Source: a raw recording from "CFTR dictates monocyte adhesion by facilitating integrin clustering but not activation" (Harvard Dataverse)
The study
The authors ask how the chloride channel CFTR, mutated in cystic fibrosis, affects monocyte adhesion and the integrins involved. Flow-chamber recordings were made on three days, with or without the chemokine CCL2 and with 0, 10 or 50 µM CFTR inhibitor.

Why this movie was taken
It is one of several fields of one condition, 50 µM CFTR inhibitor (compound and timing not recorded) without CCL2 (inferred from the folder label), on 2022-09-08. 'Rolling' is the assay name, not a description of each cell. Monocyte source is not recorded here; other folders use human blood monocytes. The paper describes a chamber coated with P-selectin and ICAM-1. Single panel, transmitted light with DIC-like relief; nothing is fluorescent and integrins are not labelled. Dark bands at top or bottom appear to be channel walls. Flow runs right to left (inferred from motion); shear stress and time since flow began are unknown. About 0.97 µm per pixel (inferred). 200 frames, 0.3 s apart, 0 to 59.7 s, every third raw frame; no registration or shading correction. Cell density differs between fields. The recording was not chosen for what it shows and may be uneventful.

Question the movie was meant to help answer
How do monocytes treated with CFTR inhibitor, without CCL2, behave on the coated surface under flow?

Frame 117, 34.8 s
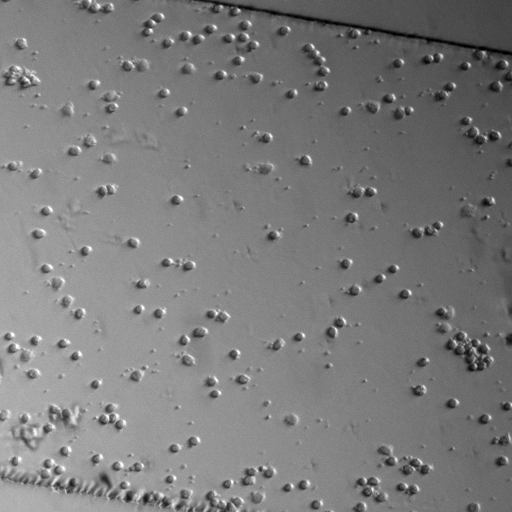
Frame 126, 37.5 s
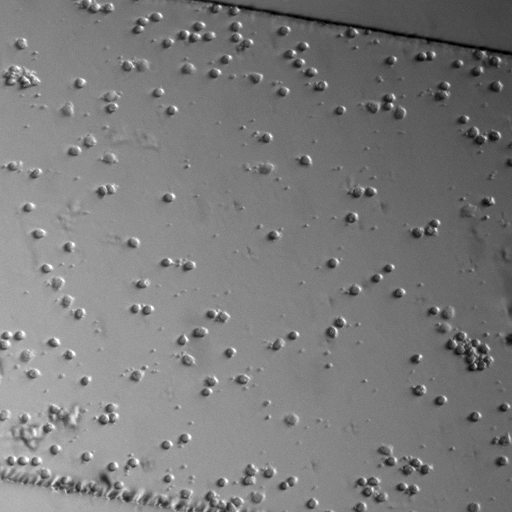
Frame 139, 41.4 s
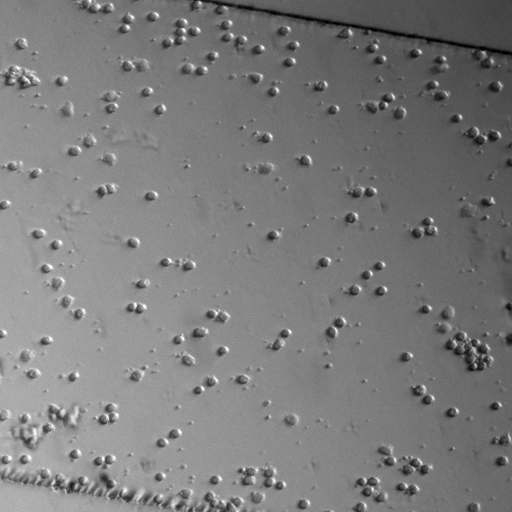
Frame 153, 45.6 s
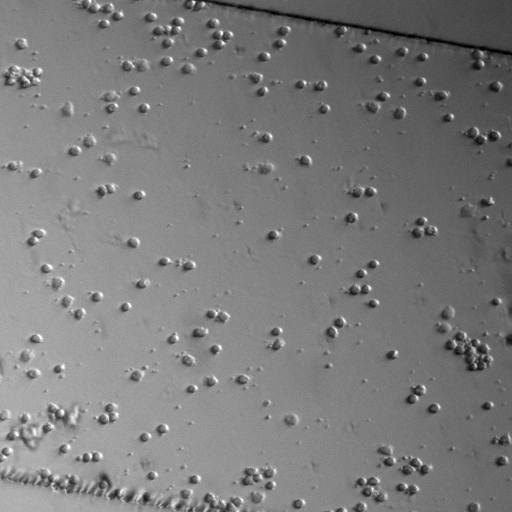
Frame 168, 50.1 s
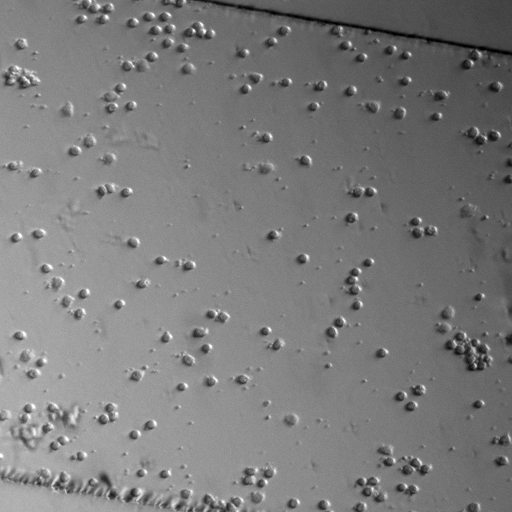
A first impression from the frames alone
Rollers are lost mostly while touching or nearing a holder, so holders may eject cells. Seen: the recorded losses at about 36.6, 40.8, 53.1-54, 56 and 58.8 s all happened beside or just upstream of a stationary cell, while the loss at 32.4 s was on more open surface. The cell lost at about 56 s is telling: it seems to have rolled alone for about 54 s over roughly 200 µm with no large skip in the sampled frames, and vanished only after reaching a stationary pair. Established: adherent leukocytes disturb local flow and can also capture others. Inference: riding up on a holder may lift a roller off P-selectin into faster flow, making holders ejectors as well as brakes. The notes treat them mainly as obstacles.

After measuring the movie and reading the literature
Rollers skip past cells they run into
Rolling monocytes break loose several times more often when they run into a cell just downstream, but mostly they swing or hop past it and land again; that neighbours cause more cells to be swept away for good is suggested in this movie and not shown in the others.

What could not be shown comes first. The idea that neighbours eject rollers for good is not established beyond this movie. Elsewhere, automatic counts gave 2.5 to 4 times more losses in contact, but by eye only 5 of 12 and about 7 of 20 contact 'losses' were real, against 11 of 12 and 14 of 15 in the open. Correcting for that removes most of the excess. Height, attachment breakage and the full-rate recording could not be examined.

In the main movie the observation largely stands. All five named contact losses are visible, and the f107 loss is on open surface. The long lone roller is followed without a break from f1 to f187, rests against a stationary pair for about 3 s, is over them at f188, beyond them at f189, and gone at f190. By eye about 12 of 18 clear losses happened beside a neighbour, against 38% of roller time spent that close. This list is small and was not scored blind. Merely nearing a cell adds nothing: at 11-14.5 px the release rate equals that in the open.

The stronger result concerns release, meaning a skip or a loss. In contact there were 34 in 658 s against 18 in 1,799 s in the open, 5.2 times the rate (CI 2.9-9.9). A neighbour in front gave 21 in 194 s, one behind 2 in 154 s. The same cells serve as their own controls, with 29 of 49 releases in contact where 10.5 were expected. Virtual holders give 0.76-1.22. All five other movies agree in direction for front contact, 4.3 to 13.7 times open, including two without inhibitor and one with CCL2, so this says nothing about CFTR. Rear contact was slightly above open in some, on few events.

Most released cells are not ejected. In the main movie 39 of 59 reappear just downstream, commonly beside the cell they struck. The blocker need not be stationary. Some pass over the top, many go round the side. Lift into faster flow is inference, compatible with the two- to threefold higher shear measured above adherent cells (PMC3281875), the nearest paper opened.

There is no projection or averaging, but every third raw frame is shown. A fast swing can therefore look like a disappearance, and touching cells break tracks; this inflates contact losses, though it should not favour front over rear contacts. The template also misses flat cells: it logged the f189 event as open surface. The source text and the classic collision papers were not readable, so priority is uncertain.

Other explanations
1. Tracking errors in contact. Explains most of the automatic contact-loss excess in the other movies. As the whole cause of the release asymmetry about 10%: front and rear contacts should fail alike, and sampled skips are real.
2. Apparent losses are skips recaptured on or beyond the neighbour. True for about 7 of the 20 checked contact 'losses', with 5-6 others no event or unclear. In the main movie 9 of 12 clear losses had no new downstream track within 1.5 s; at f122, f191 and f56 there was one (the f122 one looks like re-detection of its neighbour), and several were near the outflow edge.
3. Crowding or location (about 5%). Region-stratified ratios 4.6 and 2.7-3.3; virtual holders 0.75-1.25 in five movies but 0.50-0.95 in the CCL2 movie, so location could matter there in the opposite direction.
4. Rear contact also raises release or loss. Mostly no for releases, but counts are small: rear versus open 0.030 v 0.022, 0.030 v 0.023 and 0.026 v 0.009/s in three movies; for losses main 2 in 154 s v 4 in 1,799 s, and NA field 4 verified loss 4 in 297 s v 15 in 2,894 s.
5. Doublets torn off together (f131) count as contact losses without any holder.
6. CFTR inhibitor effect (under 5%): present without inhibitor too.

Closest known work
PMC3281875 (opened in passages) is the nearest opened. Same: raised shear above an adherent cell; collide, aggregate and detach states of a cell meeting an adherent one. Different: free-flowing tumour cells captured by a neutrophil, drag lowest on contact. Left as new: a count showing that rolling cells are released on catching a cell in front.
PMC4928115 (abstract only): tether breaking gives forward microjumps of neutrophils on P-selectin; no neighbour.
PMC5663538 (abstract only): rolling persistence on P-selectin; no neighbour.
Leads from memory, untested: King and Hammer on multiparticle adhesive dynamics; Kadash, Lawrence and Diamond on neutrophil collisions. Two identifiers tried were not available; they may already report this.

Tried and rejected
Measurements against the reading: no excess at 11-14.5 px in the main movie; in no-inhibitor field 3 isolated cells (>30 px) were released at 0.037/s, more than at 11-14.5 px (0.027/s); verified-loss CI includes 1 in NA field 4 (0.9-4.2; front-only 0.7-6.8); contact 'losses' often not real. The local cell-count check used as verification counts doublets and is not proof of loss. Two open 'losses' in one movie happened at flat cells that the template missed, an error in the other direction. Rejected: only firm holders act. Of 64 track ends, 18 were set aside as debris or flicker before viewing.

